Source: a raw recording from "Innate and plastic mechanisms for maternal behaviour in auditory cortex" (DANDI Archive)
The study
The authors image calcium in excitatory or inhibitory neurons of the auditory cortex of female mice while playing pure tones, pup distress calls, or calls morphed faster or slower. They ask how much cortical sensitivity to pup calls is innate and how experience with pups and oxytocin shape it.

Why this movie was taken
It is one of many recordings made to compare responses before co-housing with a mother and litter, at first retrieval and afterwards. This initially pup-naive virgin (C57BL/6) was co-housed, tested for retrieval every 12 h, and imaged here after she had begun retrieving. One grey panel shows a calcium indicator (type not recorded) in excitatory neurons in vivo; a cell brightens as calcium rises with firing. The notes list j8a as a prototypical call (most common syllable interval) and j1a and j3a as non-prototypical; sound times are not stored, so no change can be tied to a call. The clip covers 59.14 s, about 0.26 s per frame, from raw frames 859-1092 of 1220, with a 3-frame running mean (0.8 s), slight smoothing and fixed contrast. Motion and bleaching are uncorrected; scale is unknown; the picture may be rotated or mirrored. The excerpt was not chosen for its content and may be uneventful.

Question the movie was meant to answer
Do excitatory neurons respond to prototypical and non-prototypical pup calls at this stage, and which cells?

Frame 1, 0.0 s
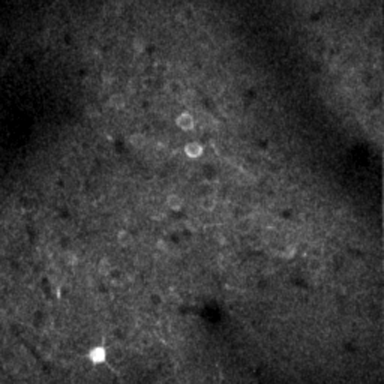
This is a patch of auditory cortex in an awake-or-anaesthetised state the record does not give, where excitatory neurons carry a calcium indicator. When such a neuron spikes, voltage-gated channels admit calcium, the indicator binds it and the cell brightens, then dims over a second or more, depending on the indicator and the size of the burst, as pumps and exchangers clear the ion. Sound reaches these cells through thalamic and local cortical input, while inhibitory interneurons, unlabelled here, shape which syllable timings drive them. The experiment asks whether, now that this female retrieves pups, her neurons respond to prototypical calls alone or also to calls with altered timing.

At this moment most of the population looks quiet: many somata are barely brighter than the surrounding neuropil, the mesh of labelled dendrites and axons. Two neighbouring neurons stand out as rings, because indicator fills the cytoplasm but is excluded from the nucleus; one frame cannot separate high expression from recent firing. One soma is filled throughout, with processes radiating from it. It too could be at the height of a calcium transient, strong enough to hide the nucleus, or could carry heavy or nuclear indicator; only its later time course can decide. The broad dark bands are probably shadows of overlying blood vessels, and small dark spots are probably unlabelled cells or vessels in cross-section.

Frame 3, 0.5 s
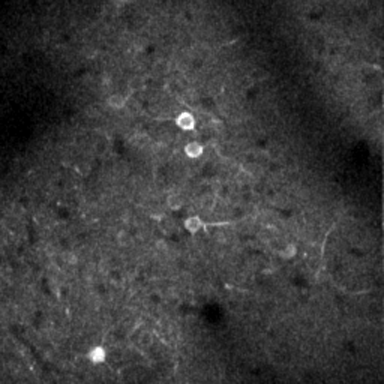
A sparse set of excitatory neurons is probably firing, lifting calcium in their somata while most neighbours stay near baseline. The upper cell of the ringed pair rises sharply within 0.3 s and stays high, with a thin process now visible beside it; its partner changes much less, so the two are not driven alike. A third soma, almost lost in the neuropil at first, lights up by 0.5 s. A straight sideways process beside it brightens one frame earlier. It carries a hooked side branch and has no clear junction with that soma, so it may belong to another neuron, and its lead should not be read as a dendrite firing before its own cell body.

Other fine processes appear while a short one at the lower-left fades and a segment beneath it comes into view, as if a slanting process were being cut at a new level, so a small focal shift contributes too. The upper cell's unchanged outline favours real calcium entry. The filled soma dims slightly, from calcium decline or the same shift. Whether a call or spontaneous activity drove this is unknown.

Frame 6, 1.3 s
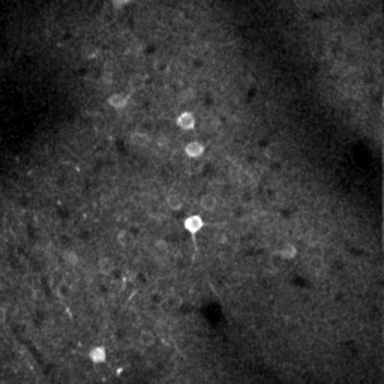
The third soma probably fires a strong burst while the tissue makes a small movement in depth. Its soma more than doubles in brightness in place between 0.5 and 1.3 s and a descending dendrite lights with it, whereas the quiet rings just above it hold nearly steady, so calcium entry explains the rise far better than a change of plane. The sideways process beside it fades as the soma climbs. That opposite course fits a process of another neuron, clearing its own calcium or leaving the plane, rather than a dendrite of this cell.

Movement is nonetheless real: long neurites disappear while others come into view, and short slanting segments in the lower-left are exchanged. Single neurites are therefore poor evidence of firing here.

The upper ringed neuron begins to dim within half a second of its peak while keeping its nucleus and outline, which fits calcium clearance after spiking. Its partner stays almost level, so it has probably not stopped firing. No call can be assigned.

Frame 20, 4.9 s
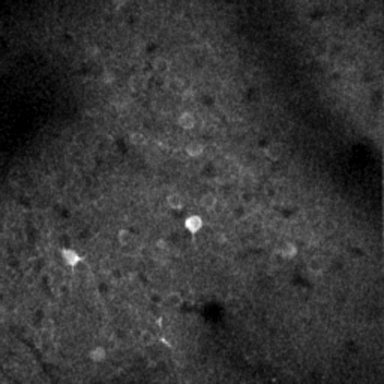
Excitatory neurons are firing sparsely and at different times, as older calcium transients decay and a new one starts. The ringed pair dims over about 3 s, the upper cell ahead of its partner, and both keep their outlines. Faint ringed neighbours stay in place throughout, so calcium clearance explains this better than a depth shift. The third soma dims until about 2.8 s, then rebounds to a second peak at 4.4 s. Its descending process strengthens and weakens with it, probably because a second burst sent spikes back into the dendrite.

Between 4.4 and 4.9 s, a barely visible soma to the left flares together with its dendrites, a strong sign of a burst. Short neurites elsewhere brighten from about 3.8 s and peak near 4.4 s, perhaps from a cell outside the plane. The filled soma fades steadily to a weak disc without changing shape, so most of its initial brightness was raised calcium, and the movie began during or just after a strong burst in it. Such staggered timing does not show whether calls drove any of these cells.

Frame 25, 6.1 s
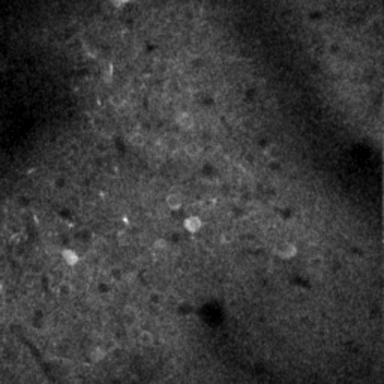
The two recently active neurons are clearing calcium while a scattered set of fine processes lights up. The left soma holds its peak until about 5.1 s and then dims, and the third soma declines over the same second. Both keep their nuclear or somatic outlines, which fits pumps and exchangers removing calcium after the bursts. Their dendrites fade almost to nothing before the somata do, as expected if thin processes clear calcium faster, although a shift in depth would also remove them.

From 5.6 s, short neurites and bright points appear across the upper-left part of the patch and strengthen together, while a soma cut by the upper edge brightens. They could be dendrites or axons of neurons outside the plane that fire together. However, some ringed cells fade, another appears below, and new dark spots emerge, so the tissue has probably moved in depth too. The points' gradual rise suits either cause, so this is not yet evidence for a call-driven ensemble.

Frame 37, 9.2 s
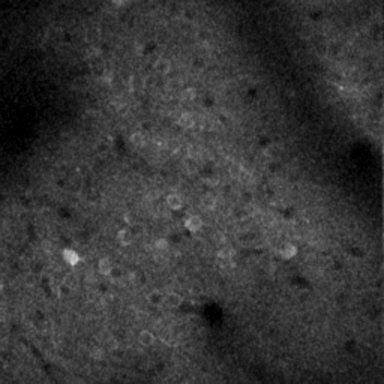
A central ringed neuron probably fires again, then clears its calcium, while the tissue drifts in depth around it. Its soma brightens between 6.7 and 7.7 s as a short process below it strengthens, which fits a burst sending spikes back into the dendrite. It then dims over about 1.5 s, at a pace suited to calcium extrusion. However, its ring is uneven by 9.2 s, so a changing plane may contribute. Fine points flash around it at 7.2 s and are mostly gone by 8.2 s, too briefly to assign to a cell.

The upper-left neurites fade by about 7.7 s while faint ringed somata emerge nearby and beside the central cell. This exchange favours movement over the synchronous firing I considered earlier. Likewise, a persistent bright point vanishes as a ringed soma appears just below it.

The left soma dims until about 7.7 s, then brightens again, most clearly by 9.2 s, perhaps starting another burst; a shift remains possible, and no call can be assigned.

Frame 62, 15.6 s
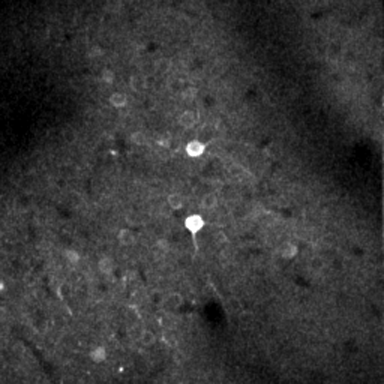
Two excitatory neurons start strong calcium transients within about a second of each other, probably from bursts of spikes. The central ringed neuron, the third soma of the opening seconds, has faded almost into the neuropil by 13.8 s. By 14.6 s it is a bright ring with its descending process lit, and by 15.6 s calcium has risen further in both. The second neuron, above it, is the lower member of the original ringed pair: barely detectable at 14.6 s, it is intensely bright a second later, with fine processes at its sides. Nearby quiet ringed cells keep their places and brightness, so calcium entry explains these rises far better than a shift in depth. Shared input could recruit both, but their staggered onsets do not show that, and no call can be assigned.

Elsewhere, the filled soma wakes from its dimmest level, peaking near 10.8 s and again near 13.3 s, probably from repeated firing that adds calcium before the first load has cleared. A ringed neuron above it brightens modestly near 12.8 s. The left soma peaks at 9.5 s and then declines with only small interruptions, so the burst suspected at 9.2 s was brief.

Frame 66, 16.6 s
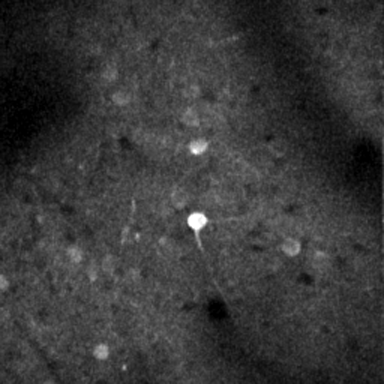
The brain probably shifts in depth and slightly sideways, while the central neuron keeps its calcium high. From 16.1 s, quiet ringed neighbours blur or lose their dark nuclei, and the lower-left neurites and bright points fade together. By 16.6 s a different neurite lies left of the central neuron, and a soma to its right has changed from a partial patch to a fuller ring. Unrelated cells changing together, along with a small common displacement, fit tissue motion better than coordinated firing.

The upper neuron dims within about a second of its peak and becomes an uneven cap without a clear nucleus. The plane is probably now cutting nearer its edge, so this drop cannot be read as calcium clearance alone.

The central soma remains at the display ceiling, hiding any further rise or early decline. Its descending process stays lit, and a sideways one appears by 16.6 s, either newly in plane or newly filled with calcium.

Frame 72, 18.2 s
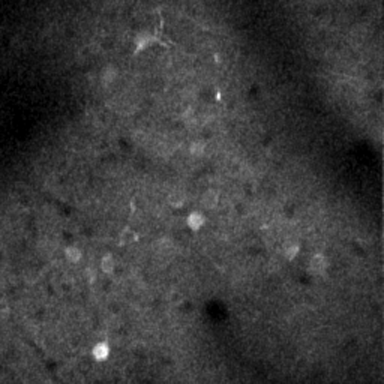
The central and upper neurons are probably clearing calcium after their bursts, while the filled soma starts another. The central soma drops from the display ceiling to moderate brightness over about 1.5 s, and its descending process shrinks to a stub by 17.4 s, while the upper soma sinks steadily almost into the neuropil. Their similar fall suits calcium extrusion, but the plane is still displaced: the central cell loses its dark nucleus, the soma to its right narrows to a wedge and a second soma appears beside that one. The neurites to the left vanish by 17.7 s and partly return by 18.2 s, as if the plane shifted away and partly back.

The filled soma keeps its place and brightens steeply from about 17.4 s, with a thin process emerging above it, which fits renewed firing. Near the upper edge, a branching cell appears at 16.9 s and stays bright, but its visible branches change between frames. It may be active, yet tissue movement is probably exposing different dendrites. Two nearby points brighten from 17.7 s, with the same uncertainty.

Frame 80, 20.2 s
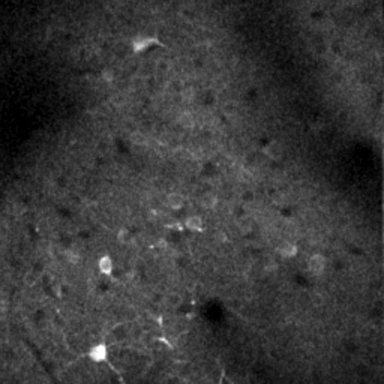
Two excitatory neurons probably fire strongly as the tissue settles after an excursion in depth that lasted from about 16 to 19.7 s. From 18.4 to 19.2 s the filled soma dims, and a ringed neuron above it merges into the neuropil while neighbouring cells and small dark spots blur. That joint loss fits brain movement, so the filled soma's dip is not clean evidence of calcium clearance.

By 20.0 s the ringed neuron is back in its former place, and at 20.2 s its ring is far brighter than before the excursion. The filled soma also exceeds its earlier level, with several dendrites now visible. Their continued rise favours calcium entry, but motion hides the onsets, so they may not have started together. The branching cell near the upper edge stays bright after the plane has returned, which strengthens the case that it too was active.

The central neuron regains its dark nucleus and is dimmer than at 18.2 s, consistent with continuing clearance plus a changed plane. Beads beside it appear from 18.9 s, during the shift, and may be axonal varicosities or pieces of dendrite.

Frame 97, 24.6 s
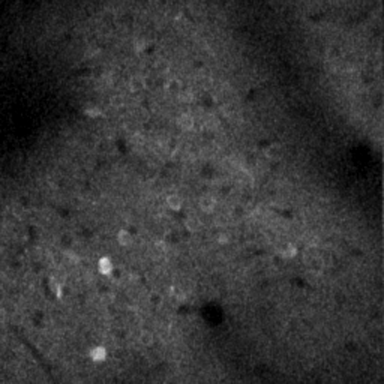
The ringed neuron holds a strong burst for about 3 s and then clears its calcium, while the filled soma below it recovers in steps. The ringed soma climbs to the display ceiling by 20.5 to 21.0 s, with a descending process lit and a second one clear by 21.8 s, as expected if spikes invade the dendrites. It stays bright until about 23.5 s, probably through continued firing or slow indicator unbinding, then dims as its processes disappear. The filled soma dims from 21.2 s, its finer dendrites fading first, but rises slightly again near 22.8 s before falling further, probably from a few more spikes.

A ringed cell just above the bursting neuron brightens briefly near 21.2 s and fades over the next seconds, perhaps a smaller burst. To the left, a short process strengthens until about 22.5 s and then weakens, following the bursting neuron's time course.

The branching cell near the upper edge also fades gradually, from about 20.2 to 24.3 s. The quiet rings and small dark spots stay in place throughout, so these declines fit calcium clearance better than drift in depth.

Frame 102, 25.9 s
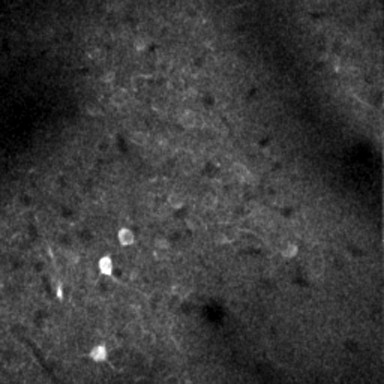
Several neighbouring excitatory neurons probably fire again within about a second, adding calcium before their last bursts have fully cleared. The bursting ringed neuron climbs from about 24.8 s to the display ceiling. One dendrite lights from its base by 25.1 s and extends outward, and a second is visible by 25.6 s, as expected if spikes invade the dendrites. The filled soma rises more modestly, its fine processes clear by 25.9 s. The short process to the left strengthens from about 25 s, and a thin neurite above it follows, perhaps part of the same cell.

The ringed cell just above stays faint until 25.6 s, then jumps to a bright ring with its nucleus still dark, so it joins later. Shared input or local excitation could link these cells, but neither is shown.

Meanwhile the tissue makes a brief small shift near 25 s: the central neuron's ring becomes a crescent and faint somata and neurites change in the upper patch. That may expose some dendrites, but it poorly explains the strong rises in somata that stay in place. No call can be assigned.

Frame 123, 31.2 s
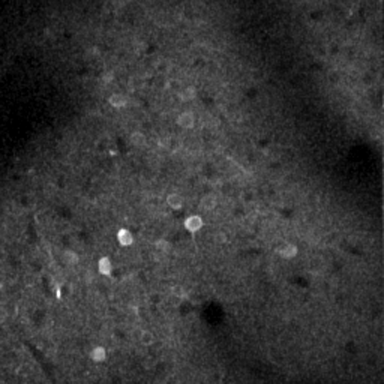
The central neuron fires a small burst and then begins a larger one, while the earlier bursting neuron clears its own calcium. The central soma is barely detectable until 29.2 s, peaks as a moderate ring at 30.0 s, dips by 30.5 s, and brightens steeply from about 31.0 s as its descending process lengthens. Neighbouring quiet rings and dark spots hold steady across both rises, so spiking explains them and movement in depth need not be invoked. The dip between them shows that the first calcium load had begun to clear before the second arrived.

The bursting neuron peaks again near 27.6 and 28.9 s with its dendrites lit, stays high until 29.4 s, then dims as calcium is extruded. The ringed cell above stays bright for over 5 s with small rebounds near 29.4 and 31 s, suggesting continued firing; the filled soma falls until 28.4 s and recovers only briefly, near 29.2 s. These neighbours therefore rose together but decay separately.

Branched neurites below flare at about 28.9 s and fade in place over about 2 s, probably a dendritic or axonal transient, though motion may contribute. No call can be assigned.

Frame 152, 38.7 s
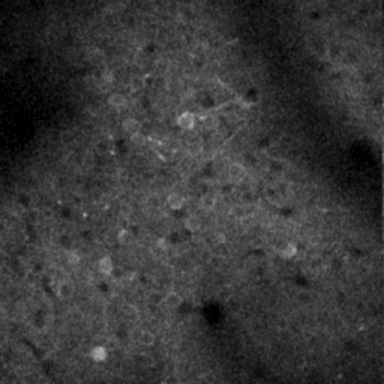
Excitatory neurons fire in succession rather than together, each clearing its calcium as another starts. The central neuron peaks at 32.0 s and the upper neuron just after it, at 32.3 s, repeating the pairing seen near 15 s. Each then falls by half in about 1 to 1.5 s and returns towards rest over several seconds. Such repeated overlap hints at shared input but does not prove it.

By 33.8 s the filled soma surges to the display ceiling and its radiating dendrites light up, as expected if a strong burst invades them. A bright short element and a thin fibre in the upper-left patch flare at the same time, from a cell not identified. The filled soma's dendrites fade before the soma dims. Its nucleus is not distinct, which could mean nuclear indicator, high calcium, or a plane that grazes the cell away from its nucleus. The bursting ringed neuron above it, now much weaker, gives two small separate peaks near 35.6 and 37.5 s, while the filled soma simply declines.

From 37.6 to 38.4 s the upper cell of the original ringed pair brightens beside a branching process, perhaps its dendrite. New rings and dark spots appear too, so movement in depth may expose some of these processes. No call can be assigned.

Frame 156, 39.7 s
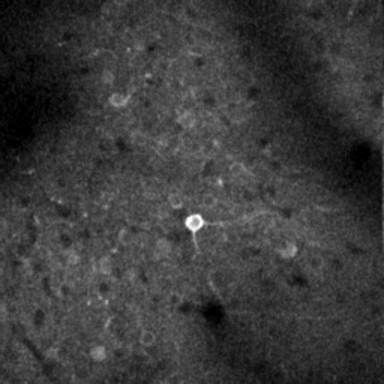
The central neuron probably fires a strong burst, while the tissue shifts in depth around it. Its soma is barely a ring until 38.9 s, strengthens slightly at 39.2 s, then brightens steeply to the display ceiling by 39.7 s, with its nucleus still darker. A descending dendrite and a long sideways one are lit by 39.4 s, as expected if spikes invade them. The ring just above it sharpens but stays dim, so movement cannot explain so large a rise. The running average stretches the onset, which was probably faster than it looks.

The upper soma dims and its branching process vanishes by 39.4 s, which suits calcium clearance. However, beads nearby fade too, and a ring right of the central cell appears and then disappears, so the changing plane contributes. A ringed cell farther left brightens into a crescent with a process, from modest firing or the same shift. No call can be assigned.

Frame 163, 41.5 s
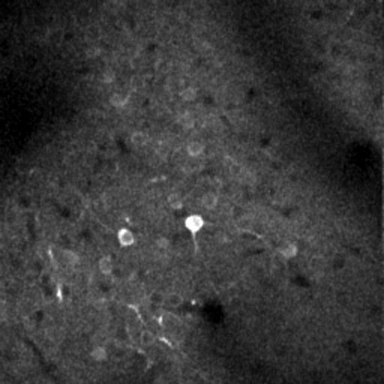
The ringed cell just above the earlier bursting neuron, to the left of the central cell, probably starts a burst as the tissue settles from a small shift in depth. Beads and fine neurites in the lower-left blur away by 40.5 s, and different processes are present by 41.0 s, so the plane has moved slightly. The ringed cell is a faint crescent before this and a modest ring at 41.0 s. It then brightens strongly by 41.5 s, with its nucleus dark, while the quiet rings change little. That fits calcium entry, although the shift blurs its onset.

The upper neuron shows only a small rise, from about 40.5 to 41.2 s, so it follows the central cell's burst weakly or not at all this time. Short neurites in the lower-left also strengthen from 41.0 s. They may be active processes, but the running average could also make newly exposed ones seem to brighten gradually.

The central soma stays at the display ceiling, its nucleus less distinct, while its sideways dendrite fades by 40.5 s. Sustained firing or slow clearance would keep the soma bright; faster dendritic clearance or the shift could remove the process. No call can be assigned.

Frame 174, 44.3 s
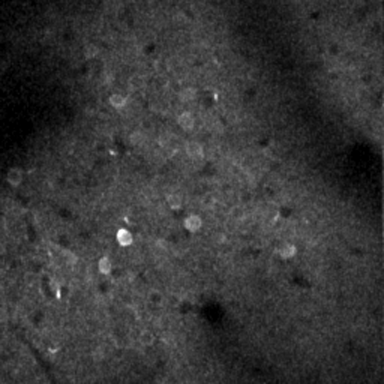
The central neuron clears its calcium while two cells on its left, the bursting ringed neuron and the ringed cell just above it, carry on the activity. The central soma falls from the display ceiling to a moderate disc over about 2.5 s, and its descending dendrite is nearly gone by 42.5 to 43.0 s. That again fits faster clearance in a thin process. The bursting neuron rises from a faint ring at 41.5 s to a bright peak at 42.5 s, then declines over the next 2 s, a compact transient suggesting a short burst and far weaker than its discharges between 20 and 30 s.

The ringed cell above dims slightly by 42.8 s, then brightens again to a second peak at 44.0 s, probably a second burst. The bright spot above it strengthens too, but the same spot was lit near 6 to 8 s while this soma was quiet, so it may belong to another cell. Lower-left neurites fade, then partly return around 43.3 to 43.8 s, and upper-patch points appear from 43.3 s and weaken by 44.3 s; the plane may have moved slightly, so these may be exposed rather than active. The two cells peak almost a second apart, as if driven separately or with different delays, and no call can be assigned.

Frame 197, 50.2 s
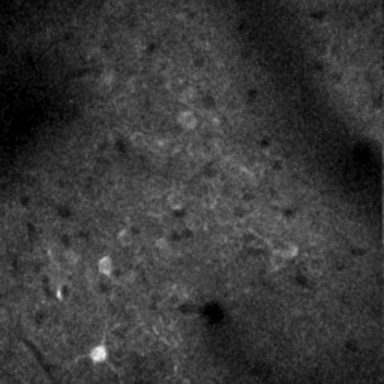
The ringed cell left of centre and the central neuron clear their calcium over several seconds, and then other cells start firing. The ringed cell falls steadily from its bright peak to a faint ring by about 48 s. Its nucleus becomes distinct again, so its earlier loss probably reflected very high calcium. The central soma fades smoothly and has nearly reached its resting level by 46.9 s, before outlines blur around 47.1 to 47.6 s, so clearance accounts for its loss.

Near 47.6 s the upper cell of the original ringed pair gives a small transient. At the same moment the hooked sideways process beside the central cell lights alone, with the central soma at rest. That process therefore probably belongs to another neuron, as its early appearance at the start of the movie suggested, although a slight shift may help expose it.

From about 48.9 s the filled soma rises from a barely visible disc to intense brightness by 50.2 s, with dendrites radiating from it, which fits another burst invading its dendrites. Branched neurites beside it appear by 48.1 s and fade as it brightens, so they probably belong to another cell. The bursting ringed neuron brightens again from about 49.4 s, as does a short process farther left, perhaps from shared input. No call can be assigned.

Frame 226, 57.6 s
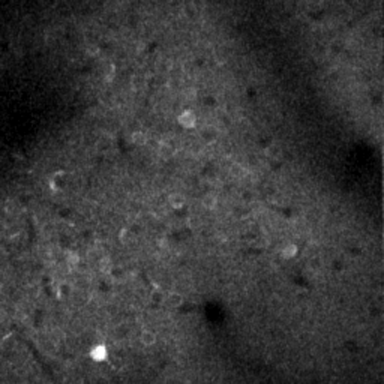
Several excitatory neurons probably fire close together and then clear their calcium separately. By 51.2 s the bursting ringed neuron reaches the display ceiling with a thin process lit, while the ringed cell above it and the upper cell of the original pair brighten modestly and the filled soma lights its dendrites strongly. A cell next to the soma on the right, unseen until now, also flares with a long dendrite, peaking at 50.7 s and gone by about 52 s. Near-coincident rises hint at shared input without proving it, and a small tissue movement then may have helped expose the new cell.

The ringed cell above dims by 52.7 s, but the bursting neuron takes about 6 s to sink nearly into the neuropil, suggesting a larger calcium load or continued firing. The left soma that burst near 5 s peaks alone at 54.5 s and fades by 56.3 s, consistent with a short burst. The filled soma dims until 55.3 s, then regains the ceiling by 56.8 s with its dendrites lit, probably from renewed firing.

The short process farther left nearly disappears at 55.3 s and returns at 56.3 s. The upper cell of the pair rises from rest after 56.1 s to a clear peak at 57.1 s in place, so it probably fires too. New crescents at 57.6 s may be merely exposed by movement. No call can be assigned.

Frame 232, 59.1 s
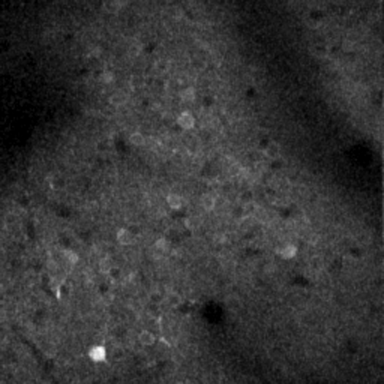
No neuron clearly starts a large somatic burst here. The filled soma stays very bright and dims only modestly by 59.1 s, so it is probably still near the start of clearing the calcium from its latest burst, with perhaps some spikes continuing. The upper ringed neuron falls steadily from its peak just before this interval while keeping its outline, as expected when calcium is cleared after a burst.

Most other changes fit the tissue settling back after a small movement in depth. The far-left crescent shrinks to a point by 58.6 s as a smaller lower-left crescent becomes a fuller ring, and the quiet ring beside the filled soma almost vanishes around 58.1 to 58.4 s, then returns. This supports my caution that the crescents at 57.6 s were merely exposed.

As that quiet ring returns, branched neurites appear beside it and strengthen by 58.9 s, so they may be newly in plane, active, or both. Farther left, a short process brightens and a faint thread extends from it toward a soma that does not brighten. That could be a local dendritic signal or a better-aligned dendrite. No call can be assigned.

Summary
Excitatory neurons admit calcium through voltage-gated channels when they spike, and pumps and exchangers clear it; here isolated bursts fell by half in about 1 to 2.3 s. Activity was sparse, strong and mostly staggered, carried repeatedly by the same few cells. The filled soma began the movie near its brightest and decayed to a faint disc by 9.7 s, then fired again near 10.8, 13.3, 18.2, 21.0, 25.9, 34.1, 51.2 and 56.8 s. The central neuron burst at 1.3, 4.4, 16, 32 and 40–41 s, with its descending dendrite lit. The upper neuron, the lower member of the original ringed pair, joined it near 16 and 32 s. A ringed neuron farther left burst near 20–23 and 26–29 s, weakly at 42.5 s, and strongly again at 51.2 s. The ringed cell just above it was active near 26–32 s and 41–45 s. The left soma burst at 5.1, 9.5 and 54.5 s. The upper cell of the pair burst at 0.8 s and more weakly at 38.4, 47.9 and 57.1 s.

One large excursion in depth, from about 16 to 19.7 s, changed which cells and processes were in plane. Smaller movements (near 0.5, 6.5, 25, 40, 47, 51 and 57 s) exchanged fine neurites but left the somata in place.

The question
Not at all for call selectivity. The movie answers a simpler question: some excitatory neurons are active at this stage. The central neuron (14.6 and 39.7 s), the ringed left-side neuron (26 and 51 s) and the filled soma (33.8 and 50.2 s) brighten strongly in place, often with their dendrites, while nearby quiet rings change little. That supports firing, but sound times are missing, so prototypical calls, altered calls and spontaneous activity cannot be separated. Among seven followed somata, 38 rises gave 20 near-coincident pairs (within 1 s), just what independent timing would give (about 20), so this minute shows no detectable common drive. It does not rule out call responses, because different cells may prefer different calls or respond with delays. Movement is a further caution: in the auditory cortex of mice, brief whisking bouts with subtle body twitches occur spontaneously, are represented in neuronal activity, and near-identical whisker movements can be triggered by tones [PMC13326863]. Aligning motion-corrected traces to the stimulus log over many trials, with body movement recorded, would be needed, plus pre-co-housing recordings to show change.

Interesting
1. The filled soma bursts more often than its neighbours and rarely shows a dark nucleus (24.6, 39 s), yet near 44–48 s, when dimmest, a shallow central dip appears. Indicator in the nucleus can go with abnormal calcium activity [PMC9699699], but two neighbours also look nearly filled, so the imaging plane missing the nucleus is a simple alternative. Low confidence. Test with a z-stack and a nuclear marker.

2. The central and upper neurons overlap near 16 and 32 s, but at 40 s the upper one barely rises, and in another recording of the same field they fire separately. Their pairing may be chance or intermittent shared input. Low confidence. Test with correlations across full recordings, then paired recordings.

3. A short process at the far lower left rises and falls with the ringed left-side neuron and the ringed cell above it (21–23, 26–31, 42–45 and 51 s), and tracks that upper ringed cell in the other recording of this field too. It may belong to a cell outside the plane that shares their input, or be a dendrite of one of them. Moderate confidence in the association, low in the cause, since movement in depth also changes it. Test with volumetric imaging and tracing to its soma.

